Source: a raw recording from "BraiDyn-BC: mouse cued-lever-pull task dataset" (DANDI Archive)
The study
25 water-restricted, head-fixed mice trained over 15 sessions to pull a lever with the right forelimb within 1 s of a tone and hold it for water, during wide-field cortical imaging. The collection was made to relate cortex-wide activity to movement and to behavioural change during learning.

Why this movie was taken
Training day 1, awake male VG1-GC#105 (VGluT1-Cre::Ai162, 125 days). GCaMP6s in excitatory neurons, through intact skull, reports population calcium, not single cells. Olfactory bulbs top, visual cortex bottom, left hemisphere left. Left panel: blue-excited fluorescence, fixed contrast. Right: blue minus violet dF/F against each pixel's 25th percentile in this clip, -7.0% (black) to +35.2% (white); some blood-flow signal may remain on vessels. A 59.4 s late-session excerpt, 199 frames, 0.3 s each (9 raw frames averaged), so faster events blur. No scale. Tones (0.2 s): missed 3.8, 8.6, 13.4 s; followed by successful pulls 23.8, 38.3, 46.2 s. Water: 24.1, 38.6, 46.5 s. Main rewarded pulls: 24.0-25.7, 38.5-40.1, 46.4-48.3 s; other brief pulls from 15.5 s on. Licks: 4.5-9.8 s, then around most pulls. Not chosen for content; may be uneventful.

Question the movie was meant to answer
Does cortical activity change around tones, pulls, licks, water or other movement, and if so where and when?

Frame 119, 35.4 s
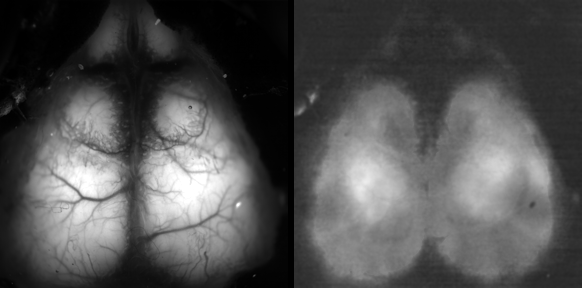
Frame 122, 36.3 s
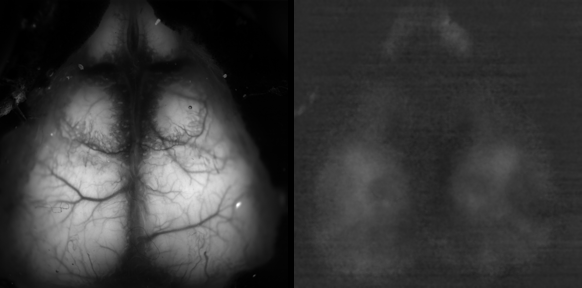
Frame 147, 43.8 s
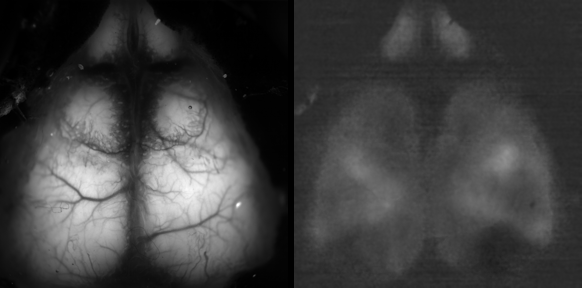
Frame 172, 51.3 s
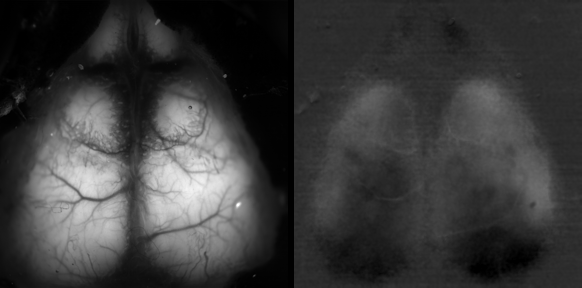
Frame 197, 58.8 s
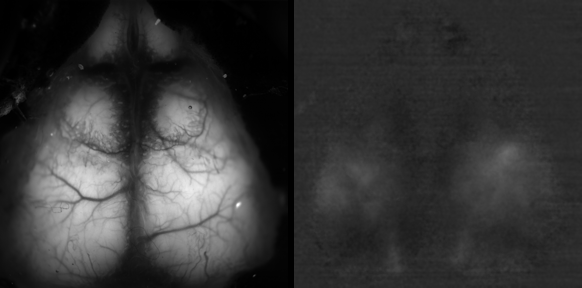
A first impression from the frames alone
Pull-linked bursts run on a nearly fixed beat of about 3.9 s, and two rewarded trials fall on it. The reported pulls at 30.7, 34.6, 38.5, 42.5 and 46.4 s are 3.9, 3.9, 4.0 and 3.9 s apart. Uncued and cued pulls alternate in this series, and the frames show a burst with each pull and a near-reference or low state between them (30.3, 37.2, 42.3, 45.6 s). The pulls at 38.5 and 46.4 s followed tones, yet came when the preceding spacing predicted a pull. Frontal cortex was reported to rise before both tones. The last pulls (48.8, 51.3, 54.1, 57.1 s) come faster, 2.5-3.0 s apart, and no tone follows. The mouse may be timing its pulls internally, perhaps near the 4.8 s spacing of the first three tones, so some day-1 'hits' could be well-timed self-paced pulls. Alternatively, the task may deliver tones only after a lever-free wait, which would tie tones to earlier pulls. The uncued intervals would still need explaining. Five pulls are too few to prove a rhythm.

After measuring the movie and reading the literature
Evenly spaced lever pulls mostly fit task timing
For about 16 seconds a mouse pulled its lever roughly every 3.9 s with a burst of brain activity each time, but the task plays its tone about 3-4 s after the last pull, which accounts for two of the four equal gaps; whether the mouse timed the other two itself cannot be told from this clip.

The test that would settle this, the whole-session lever trace, could not be run, and the three hits in the day-1 clip do not by themselves exclude self-paced pulling (conditional p = 0.04-0.72).

The mouse did what the first reader described. Between 30.7 and 46.4 s it began five pulls 3.9, 3.9, 4.0 and 3.9 s apart, and 5 of 5 came with a cortex-wide calcium burst rising from a trough, also present in the uncorrected fluorescence. The regularity is confined to 4 of 13 intervals. The others run from 1.2 to 4.4 s, release-to-pull gaps within the run vary from 2.4 to 3.9 s, and neither pulls nor cortex have a significant period over the clip. None of five other movies has such a run.

The task makes much of the pattern. Tones follow a random 3-4 s interval, and a pull extends the wait by another 3-4 s. In 22 of 22 cases the first tone after a pull came 3.2-4.5 s after release, and 0 of 58 pulls made without an intervening tone came later than 4.0 s after release. Two of the four equal intervals end in cued pulls and are constrained in this way. The absence of tones after 48.8 s fits too, because the mouse kept pulling early.

Were the hits lucky self-paced pulls? In this mouse, 7 of 7 rewarded pulls, 3 on day 1 and 4 on day 8, followed the tone by 0.2 s, while the time since the previous pull ranged from 3.4 to 4.8 s. A self-paced model restricted to pulls that fall after the tone rarely gives this (p from <0.001 to 0.021). That favours tone-triggered hits, with two limits: four trials are from after learning, and other mice's three rewarded latencies were 0.1, 0.6 and 0.6 s.

What remains is two uncued intervals of 3.9 and 4.0 s. With the tone rule simulated, so tight a run has a probability of 0.4-3%, or up to 9% with a looser tolerance, before correcting for selection from 3.3% of a session. Anticipation could produce them, but most tone-free waits (46 of 58) are under 3 s. Frontal cortex rises before two hit tones and hardly before the third; over all movies a pre-tone rise preceded 8 of 16 responded and 5 of 24 missed tones, p = 0.07. The cause of the bursts is untested.

The nearest paper opened, PMC9671502, already reports pull intervals peaking at a 3 s lockout and pulls at preferred slow cortical phases. I conclude: a real but short regular stretch, partly made by the task rule; hits probably tone-triggered in this mouse; self-timing of the uncued pulls not established.

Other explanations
(1) Learned waiting that anticipates the tone, for UNCUED pulls: about 30% that it contributes. For: 2 of 2 uncued intervals in the run are 3.9-4.0 s; frontal rise before 2 of 3 hit tones. Against: only 12 of 58 tone-free waits lie at 3.0-4.1 s and 46 are shorter; the run ends at once in 2.4-3.0 s intervals; the tone cut-off limits what can be seen.
(2) Day-1 hits were self-paced pulls that happened to follow a tone: about 12%. For: main clip alone cannot reject it. Against: 7 of 7 rewarded latencies of 0.2 s across days 1 and 8.
(3) A spontaneous slow cortical/arousal oscillation drives pulls: about 10%. For: day 8 cycle near 4.5 s (0.38, 0 of 500 surrogates). Against: 5 of 6 movies, including main, show no significant recurrence, and the mostly pull-free day-4 clip shows none. The day-8 cycle could come from task spacing.
(4) Artefact: about 3% for the bursts. Vessel lines are visible in frames 131, 144, 158, so some blood-flow signal remains; but the uncorrected left panel correlates 0.91 with the right, and pull times come from the lever sensor. Averaging 9 raw frames (0.3 s) blurs onsets but cannot create a 3.9 s spacing. Excerpting can make it look special: this is 1,791 of 54,000 raw frames, 3.3% of the session, and the run was selected within it.
(5) Entrainment to the earlier 4.8 s tones: about 3%; 4.4-4.9 s is the ordinary miss-to-tone spacing, 15 of 15 cases.

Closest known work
PMC9671502 (opened) is nearest: head-fixed mice pulling a lever under wide-field imaging with a 3 s lockout; inter-pull intervals peak at 3 s in 4 of 6 mice and pulls occur at narrow phases of slow cortical fluctuation. Same: a lockout shapes pull intervals, and cortical state precedes pulls. Differs: no tone, many sessions. Left as new: only that a similar spacing might appear within day 1 of a cued task, which this clip does not establish. PMC13738511 (opened; abstract only): rotational phase of resting-derived brain-wide activity at a randomly timed cue predicts whether the mouse pulls; no pull rhythm in the text available. PMC12307678 (opened): source paper, same rule. PMC12005370, PMC9699698 (not opened; search abstracts): waiting and premature actions in rats, striatum.

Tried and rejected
Whole-clip periodicity of pulls (p = 0.29) and cortex (p = 0.20): no support. Repeat-interval test: main p = 0.025, day 8 p = 0.13, three others p > 0.6. My first test of the hits permuted waits against tones (p = 0.0004); it allowed pulls before the tone and so overstated the evidence. I replaced it with a conditional self-paced model: 7 trials p from <0.001 to 0.021, main clip's 3 trials p = 0.04-0.72. Pre-tone frontal rise as a response marker: rise above 0.1 in 8 of 16 responded and 5 of 24 missed tones, medians 0.08 and -0.03, p = 0.07, tones pooled over mice: not established. Full-session lever trace: unavailable.

